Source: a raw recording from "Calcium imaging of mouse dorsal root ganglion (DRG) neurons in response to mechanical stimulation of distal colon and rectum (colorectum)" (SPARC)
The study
The authors keep the ganglia connected to the colorectum ex vivo, in warmed Krebs solution, stimulate the colorectum mechanically (distension, mucosal shear) and then with chemicals (acidic hypertonic solution, inflammatory soup), to characterise the chemosensitivity of colorectal afferents and locate them among the thoracolumbar and lumbosacral DRGs.

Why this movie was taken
It is one of many recordings, per ganglion and stimulus. This one is the L1 ganglion of a male mouse, 20.7 weeks, zymosan group. The file name suggests graded distension (15 to 60 mmHg); onset times are not recorded. VGLUT2 sensory neurons express GCaMP6f (brighter when calcium rises); only a small share of a ganglion's neurons serve the colon. Widefield. Top: fluorescence as deposited, reduced in size. Bottom: same field, aligned, each spot's rise over its baseline relative to its surroundings (black none, white 4%), lightly smoothed; field-wide changes are hidden, and movement, focus shifts or debris can also light it up. 175 frames, 0 to 34.8 s, one in 12 of 2100 kept, so brief events can be missed. Scale not recorded. The recording was not chosen for its content and may be uneventful.

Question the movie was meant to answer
Do any neurons in this ganglion change their calcium signal during colorectal distension, and if so, which and when?

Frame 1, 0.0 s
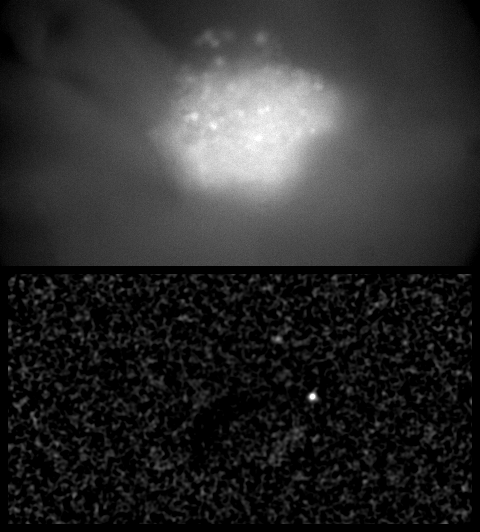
The system is an L1 dorsal root ganglion still wired to the colorectum. Its pseudounipolar neurons each send one axon branch to the periphery and one toward the spinal cord. When distension stretches the gut wall, mechanically gated channels in colonic endings depolarise them and spikes travel to the ganglion. Spikes that invade the soma open voltage-gated calcium channels, and GCaMP6f brightens within a fraction of a second, then fades more slowly as calcium is cleared. The recording asks which few of these VGLUT2 neurons respond to graded pressure.

The ganglion is packed with GCaMP-expressing somata, seen as a dense glowing mass with individual cells resolved at its upper side and a few lying just beyond it. The brightest resting cells are not necessarily active, since expression level and focus also set brightness.

One soma-sized spot near the ganglion's lateral margin already stands well above its own baseline, matching a small bright point in the raw image. This is probably a neuron with raised calcium, firing spontaneously or still recovering from earlier activity. A second, much fainter rise lies at the upper edge. Almost all other neurons appear quiet. With stimulus onset unknown, neither rise can be tied to distension, and a single frame cannot exclude movement or debris.

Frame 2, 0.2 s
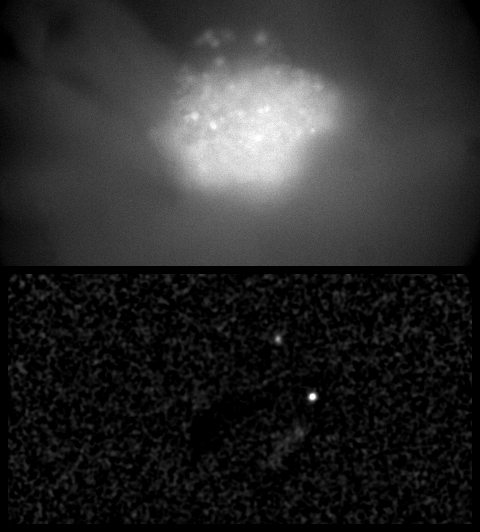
The neuron at the lateral margin still holds its calcium high: 0.2 s on, its GCaMP signal sits at the same place with no visible fall, and the matching bright point persists in the raw image. Staying put makes drifting debris less likely, though not a fixed bright speck or a focus shift. The interval is too short to separate ongoing firing from slow clearance, since somatic calcium in sensory neurons usually outlasts a spike burst by longer than this. The display is also clipped at 4%, so a further rise or small decline would not show.

The faint spot at the upper edge also persists and is now a little more distinct, mostly because the surrounding noise has dropped. It may be a second, weakly active neuron. The diffuse band along the lower lateral edge is wider than a soma and follows the ganglion's border, so it is more likely slight tissue movement than firing. No new neuron has joined, so there is still no sign of a distension response beginning.

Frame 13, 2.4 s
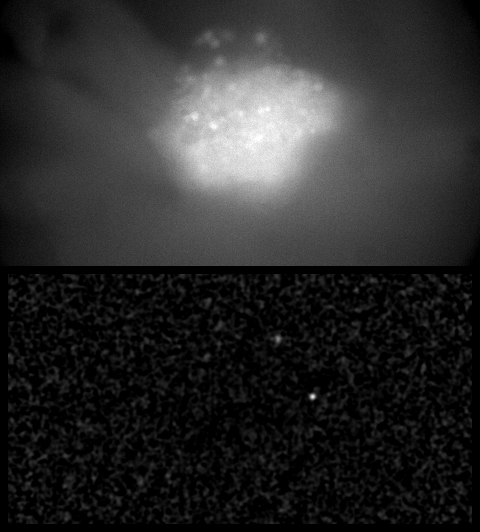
The neuron at the lateral margin is now clearing calcium. Its GCaMP signal, clipped at the top of the display at first, falls steadily over about 2 s to a smaller, less bright spot, and its bright point in the raw image has nearly merged into the surrounding tissue. A fixed speck would not fade this way, and a focus shift should have dimmed neighbouring cells too, so this looks like a real transient that began before the recording. GCaMP6f itself usually releases calcium faster than this, so the pace probably reflects the soma pumping calcium out and into its stores after firing slowed or stopped.

The neuron-like spot at the upper edge stays weakly raised, with no change beyond flicker. The diffuse band along the lower border has come and gone and is now lost, which fits slight movement. No new neuron has clearly switched on, so a distension response has yet to appear.

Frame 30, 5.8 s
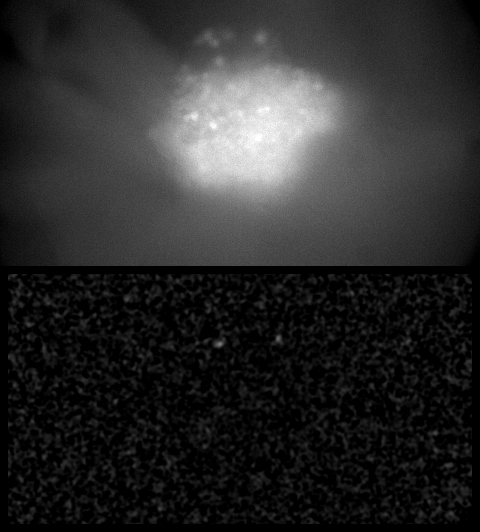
The neuron at the lateral margin is finishing its recovery. Its GCaMP signal is much weaker at 3.0 s, faint from 3.8 to 5.0 s, and close to the noise by 5.8 s, with no sizeable rebound. In DRG somata GCaMP6f usually returns to baseline within 1 to 2 s of a spike [PMC6513768], so a fall lasting about 5 s suggests that firing tapered off, or that this soma's pumps and stores clear calcium slowly after a heavy load.

A second upper-edge cell has probably become active. A faint spot, farther from the lateral margin than the earlier upper-edge one, appears at 2.4 to 2.8 s, dips near 4.0 s and is strongest at 5.6 s, about 4% above its baseline. The ganglion held its position until 5.2 s, so the first part of this rise is unlikely to be tissue movement, and sparse firing is the better reading. The older upper-edge spot stays raised but is weakening.

From 5.2 s the whole ganglion shifts sideways by far less than a soma's width. A filling gut could tug on the attached nerve this way, but that is a guess, and no group of neurons switches on with it.

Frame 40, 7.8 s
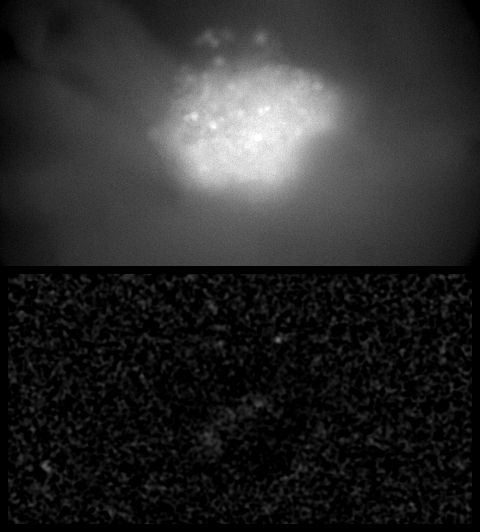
A broad part of the ganglion's interior brightens weakly at 7.6 to 7.8 s, but this is not yet convincing neuronal firing. The rise forms a diffuse oblique band through the deeper-lying mass of somata, much wider than one cell. Several out-of-focus neurons activated together could look like this, since their GCaMP light blurs in widefield. A slight tilt or focus change fits at least as well. The ganglion keeps the sideways shift that began at 5.2 s and settled by about 6 s, and it does not move in the image plane as the band appears, so a fresh sideways movement is not the cause. If neurons are responding, the band should persist or resolve into somata.

The upper-edge cell farther from the lateral margin has dimmed since 5.6 s, with a partial recovery near 7.4 s. It does this while the tissue is still, which suits a neuron firing sparsely better than movement. The other upper-edge spot stays weakly raised. The lateral-margin neuron stays quiet after its recovery, so the tissue shift has not recruited it.

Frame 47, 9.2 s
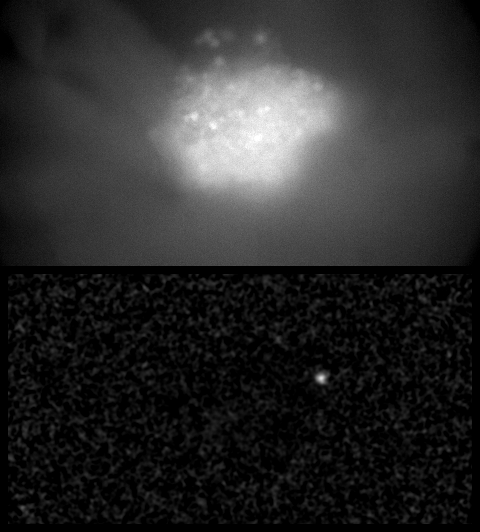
A second neuron near the ganglion's lateral margin is now loading with calcium, the first strong onset in the recording. It lies a few soma widths from the cell that was active at the start and slightly nearer the upper edge, so it is a different neuron. Its GCaMP signal is faint at 8.2 s and climbs at one fixed, soma-sized place until 9.2 s, with no decay yet. One spike would give a small, quick rise, so a climb lasting about a second probably means repeated spikes invading the soma, each letting in calcium before the last load is cleared. The onset comes almost 3 s after the ganglion's sideways shift began, so if that shift marks a pressure rise, this cell either responds late or is firing spontaneously.

The diffuse interior band strengthens until about 8.4 s, then has nearly vanished by 9.2 s without resolving into somata, which favours a tilt or focus change. The neuron keeps brightening as that band fades, so the same cause is unlikely to explain both. The upper-edge spot nearer the lateral margin drops to about half its earlier level, and no other neuron clearly joins.

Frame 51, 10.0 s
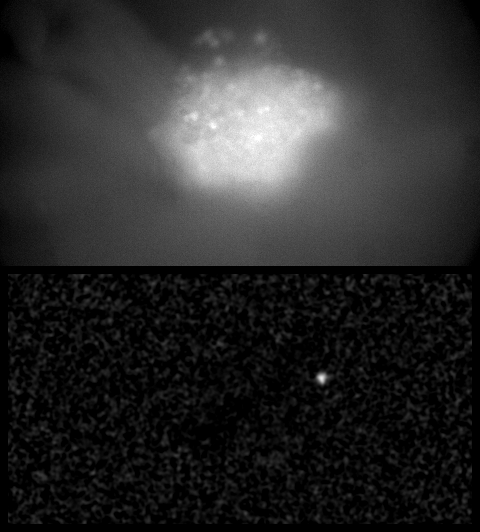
The active neuron near the lateral margin has almost stopped loading and is holding its calcium high. Its GCaMP signal creeps up only slightly from 9.2 to 10.0 s, just under the display limit, so the plateau is probably real rather than clipped. A soma that had fallen silent should have begun to dim: the first transient in this recording, in its neighbour, faded visibly over about 2 s, and GCaMP6f usually releases calcium faster than that. The simplest reading is that spikes are still arriving and calcium entry nearly balances extrusion and uptake into stores. Slow clearance after a burst is less likely, but not excluded over 0.8 s. Sustained firing would suit a slowly adapting afferent under held pressure, though spontaneous firing could look the same.

The interior band is gone, and part of that region now reads slightly darker than its surroundings, again favouring a tilt or focus change. The upper-edge spot stays dim, at under half its opening brightness. No second neuron clearly joins, so there is no sign of a shared response.

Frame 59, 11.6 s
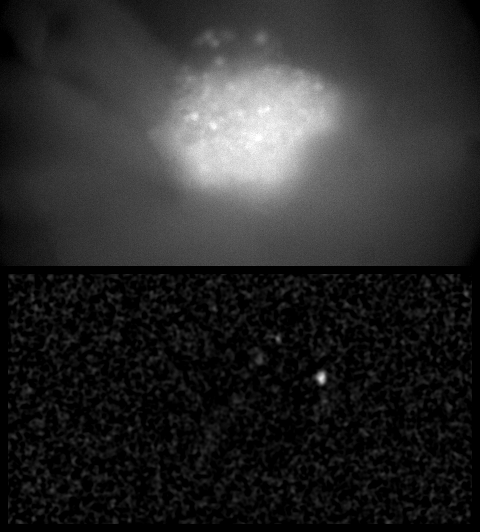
The neuron near the lateral margin is still holding its calcium high, and a cell deeper in the upper part of the ganglion has probably fired briefly. The first cell's GCaMP signal dips around 11.2 s and recovers, so calcium is being replaced about as fast as the soma removes it. A recovery without new spikes is hard to explain, which strengthens the case for continuing firing and makes slow clearance after one burst less likely.

The deeper, soma-sized spot emerges from 10.2 s, peaks at about 11.0 s, roughly 3% above baseline, and is weaker by 11.6 s. Its rise begins as the ganglion springs back from its sideways shift at 10.1 s. The shift back is over within one sampled frame while the cell keeps brightening for most of a second, so a short burst fits better than movement. If the shift reports gut filling, a response to release is possible, but one coincidence cannot show it.

The upper-edge spot nearer the lateral margin, raised from the start and dim since about 8.6 s, brightens again from 11.2 s at the same place. Different time courses in these cells leave coincidence open.

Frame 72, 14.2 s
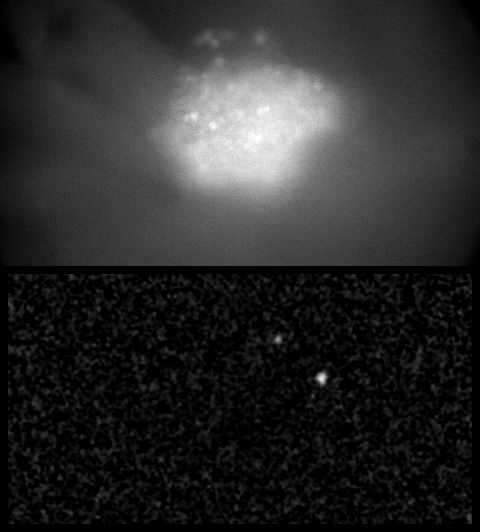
The neuron near the lateral margin is still loaded and even creeps higher, reaching its greatest calcium rise, about 6% above baseline, near 13.4 s. That is some 4 s after its steep climb ended and twice the time the opening transient took to fade, so spikes are very probably still arriving and outpacing or matching removal. From 11.9 to about 12.6 s the ganglion shifts sideways again, farther than at 5.2 s, and stays there. If that reports a second, larger pressure step, this cell barely notices it: its slow creep began before the shift and shows no jump.

The upper-edge cell nearer the lateral margin keeps strengthening at the place where it was raised at the start, so this is a return of the same cell rather than a new recruit. Its climb also began before the shift.

The deeper cell fades by 12.0 s, returns at 13.2 s almost as strongly as before and is lost by 14.2 s. Two brief rises at one place suit sparse repeated firing better than flicker. A faint glimmer also appears at 14.0 s where the opening neuron lay. Most of the ganglion stays quiet.

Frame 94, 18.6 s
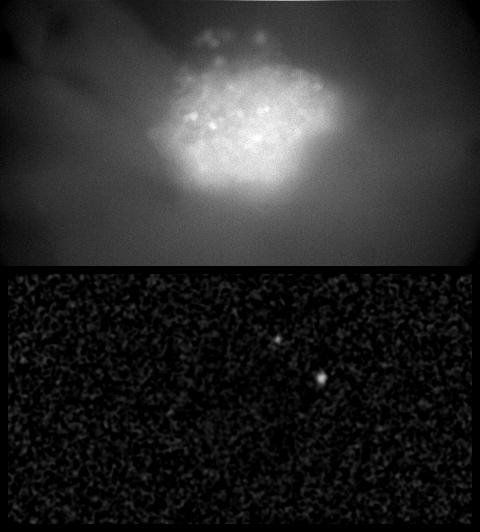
The neuron that was loaded at the start fires again, weakly, while its neighbour's plateau sags. At the opening neuron's place a small GCaMP rise, about a quarter of its opening size, glimmers at 14.0 s, peaks at 15.0 s and is gone by about 16.2 s. That probably means a short burst of few spikes, so these two lateral cells can be active together.

The neighbour is still holding its calcium high more than 9 s after its climb ended, but it is about a quarter dimmer at 18.6 s than at 14.2 s. Spikes are probably still arriving at a lower rate, so calcium settles at a lower balance between entry and removal. Adaptation of a colonic ending could do this, but so could drifting spontaneous firing, indicator bleaching or a slight focus change. The upper-edge cell is strongest around 15.4 s and then eases too.

The ganglion springs back at 16.7 s and shifts sideways again, farther, at about 18.3 s. Neither lateral neuron changes abruptly at the spring-back. If the movement reports pressure being released, their firing does not simply follow it. The deeper spot does not return.

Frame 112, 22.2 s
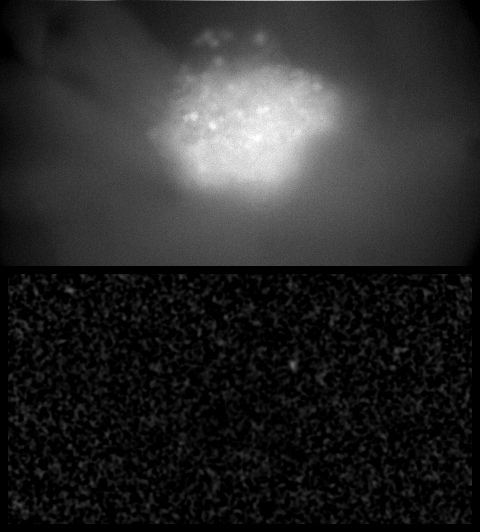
The long-active neuron near the lateral margin has stopped its sustained firing and is clearing calcium. Its GCaMP signal, already sagging, holds until about 20.4 s, then falls to almost nothing at 22.2 s. This fall over about 2 s resembles the opening transient's. It supports the view that continuing spikes had kept calcium high for some 11 s. The upper-edge cell drops out first, faint by 19.8 s and close to the noise after 20.4 s.

Both cells switch off while the ganglion stays in the sideways position it took at about 18.3 s. If that shift marks held distension, release of pressure cannot explain their ending; adaptation or the end of spontaneous bursts fits better.

A further neuron, lying between them, starts to fire. Its signal appears at 18.8 s, about half a second after the shift, peaks near 19.2 s at about 4% above baseline, falls by 20.0 s, then flickers at about half that height through 22.2 s. It falls while the tissue stays shifted, so displacement alone does not explain it. A response to a pressure step is possible, but so is coincidence. It lies several soma widths from the deeper spot of 11.0 s, so it is a different cell.

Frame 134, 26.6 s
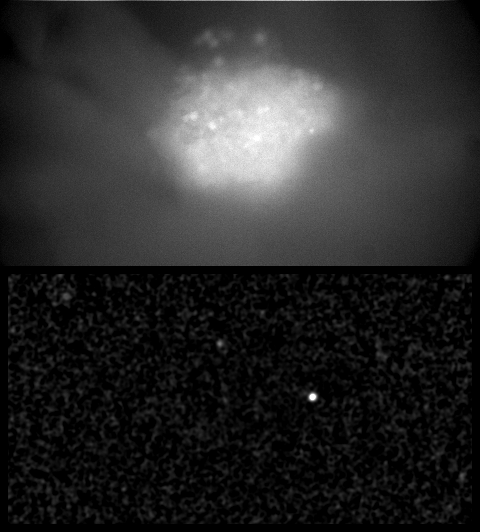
The neuron that was loaded at the start of the recording is loading again. Its GCaMP signal is absent at 25.0 s, distinct at 25.8 s and clipped by 26.2 s, at the opening neuron's exact place and a few soma widths from the one that had just cleared. So large a climb within about 1.2 s suggests dense spiking that lets calcium in faster than the soma removes it.

The ganglion springs back at 23.1 s and shifts sideways again at about 24.9 s, the largest shift so far, and the neuron's rise begins 0.3 to 0.6 s later. An afferent with a high pressure threshold would fit if the shift reports a strong distension step. The same cell was loaded at 0.0 s, before any shift, so spontaneous bursting remains open.

The neuron that began at 18.8 s keeps flickering, with peaks at 24.4 and 25.4 s, and fades by 26.0 s. The weak upper-edge cell farther from the lateral margin, last raised at 2.4 to 8 s, has crept up again since about 22 s and stays raised. Its slow start, well before the latest shift, does not suggest shared distension input.

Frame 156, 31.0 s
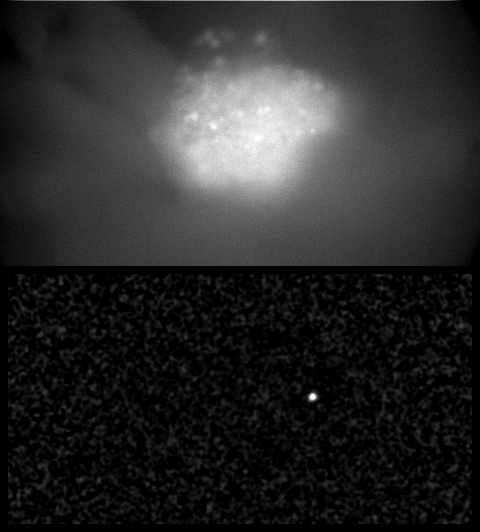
The reloaded lateral-margin neuron is still holding a large calcium load, so spikes are very probably still reaching its soma. Its GCaMP signal stays clipped in the rise display, but the raw fluorescence shows a peak about 13% above baseline near 27.4 s and then a slow decline to about 11% at 31.0 s. Its opening transient lost more than half its height in 3 s, so so shallow a fall over nearly 4 s argues for continuing, slowly adapting firing rather than clearance after one burst.

The ganglion springs back at about 29.6 s. The neuron's decline does not quicken then, as it should if its firing depended only on held stretch; residual gut filling, after-discharge or spontaneous firing could keep it going.

The upper-edge cell farther from the lateral margin weakens at 27.4 s, flickers back at 28.0 s and is lost by about 29 s, so it does not share the sustained response. The flickering neuron of 18.8 to 25.4 s does not return, and no other cell joins. Activity confined to one cell suits a sparsely represented colonic afferent, but also a spontaneously firing neuron.

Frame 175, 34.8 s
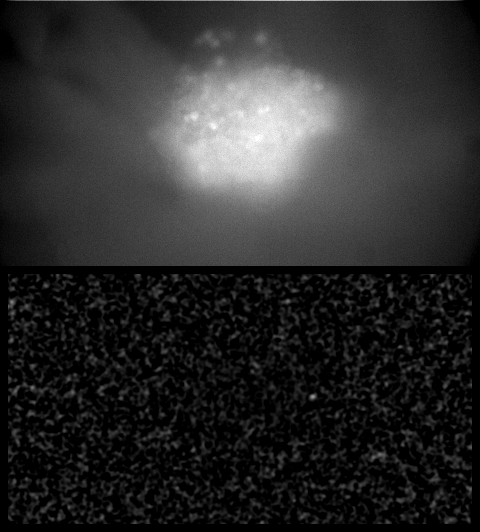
The neuron at the lateral margin is now clearing its calcium load, so its spiking has probably stopped or become sparse. The raw fluorescence falls from about 11% above baseline at 31.0 s to about 4% at 34.8 s, at a pace close to its opening recovery. Other somata stay sharp, so focus loss is unlikely. The load had still been about four fifths of its peak at 31.0 s, so firing probably continued until about then. The faster fall begins more than a second after the ganglion sprang back at 29.6 s, so an afferent that outlasts its stimulus and a spontaneous burst coming to its end both remain possible.

The deeper neuron seen at 11.0 and 13.2 s fires once more: a brief, weak rise at the same place peaks at 31.8 s and is nearly gone by 32.4 s, with the tissue still. No other neuron clearly joins; noise is higher in the last frame, so faint signals there cannot be judged.

Overall, a few neurons changed their calcium, most strongly two at the lateral margin. The ganglion's four sideways shifts suggest when the gut was distended, but most episodes do not keep step with them.

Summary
The L1 ganglion houses sensory neurons, a few of whose axons reach the colorectum. Spikes that invade a soma open calcium channels and brighten GCaMP6f, then pumps and stores clear the calcium. Only a few of the many labelled neurons changed, and two neighbours near the lateral margin dominated.

Neuron A was already about 10% above baseline at 0.0 s and recovered by about 5.8 s. It fired weakly around 15.0 s, reloaded steeply from 25.2 s to about 13% near 27.4 s, declined slowly to 31 s and was still clearing at 34.8 s. Neuron B, slightly nearer the upper edge, loaded from 8.2 s, was highest near 13.4 s, sagged and had nearly cleared by 22.2 s. Four weaker cells also changed: an upper-edge cell raised from the start, dim at about 9 to 11 s and gone after about 20.4 s; a second upper-edge cell at 2.4 to 8 s and about 22 to 28 s; a deeper cell at 11.0, 13.2 and 31.8 s; and a third neuron flickering from 18.8 to 25.4 s.

The whole ganglion also shifted sideways four times, by far less than a soma's width, each time farther: about 5.2 to 10.1, 11.9 to 16.7, 18.3 to 23.1 and 24.9 to 29.6 s. Four holds of nearly 5 s match the graded distension of 15, 30, 45 and 60 mmHg, 5 s each, published for this kind of preparation [PMC6513768]. The same pattern recurs in another distension recording of this ganglion and not in its two shear recordings, so the shifts probably mark the pressure steps.

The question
The movie answers the first part: A and B clearly changed their calcium, and the four weaker cells probably did. Whether distension drove them is not established. Taking the shifts as pressure steps, A's largest rise began 0.3 to 0.6 s after the fourth and largest, so A is the best candidate for a high-threshold response. The third neuron began about half a second after the third step. Against this, A was loaded before the first step, and fired on after the fourth. B started almost 3 s into the first step, ignored the first release, and ended during the third hold, so held pressure does not explain it. In the other distension recording A and B stayed flat, though its focal plane may differ, and the third neuron fired before the first step. B, the third neuron, the deeper cell and the second upper-edge cell were also active in shear recordings, some from the first frame. Ongoing spontaneous firing therefore explains most of what is seen. No pressure record exists to settle it.

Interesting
1. A's strong reload followed the largest tissue shift within about half a second. It might be a high-threshold afferent with additional spontaneous firing, or a spontaneous burster caught by chance. One coincidence is weak evidence. Repeated 60 mmHg steps with a synchronised pressure log would test it.

2. B held a plateau for about 11 s across steps and releases, while A rose about twice as high and sagged slowly over 4 s. This could reflect different firing rates, or different calcium handling and GCaMP expression. I am confident the time courses differ, less so why. Full-rate traces with recordings from the attached nerve would separate spiking from clearance.

3. Several weak cells flickered repeatedly at fixed places, here and in this ganglion's other recordings. They may fire spontaneously, perhaps sensitised by zymosan or by the dissection, and some may not serve the colon at all. I have moderate confidence that they are neurons. Unstimulated baselines, saline controls, retrograde tracing from the colon and silencing the colonic endings with lidocaine would distinguish these.

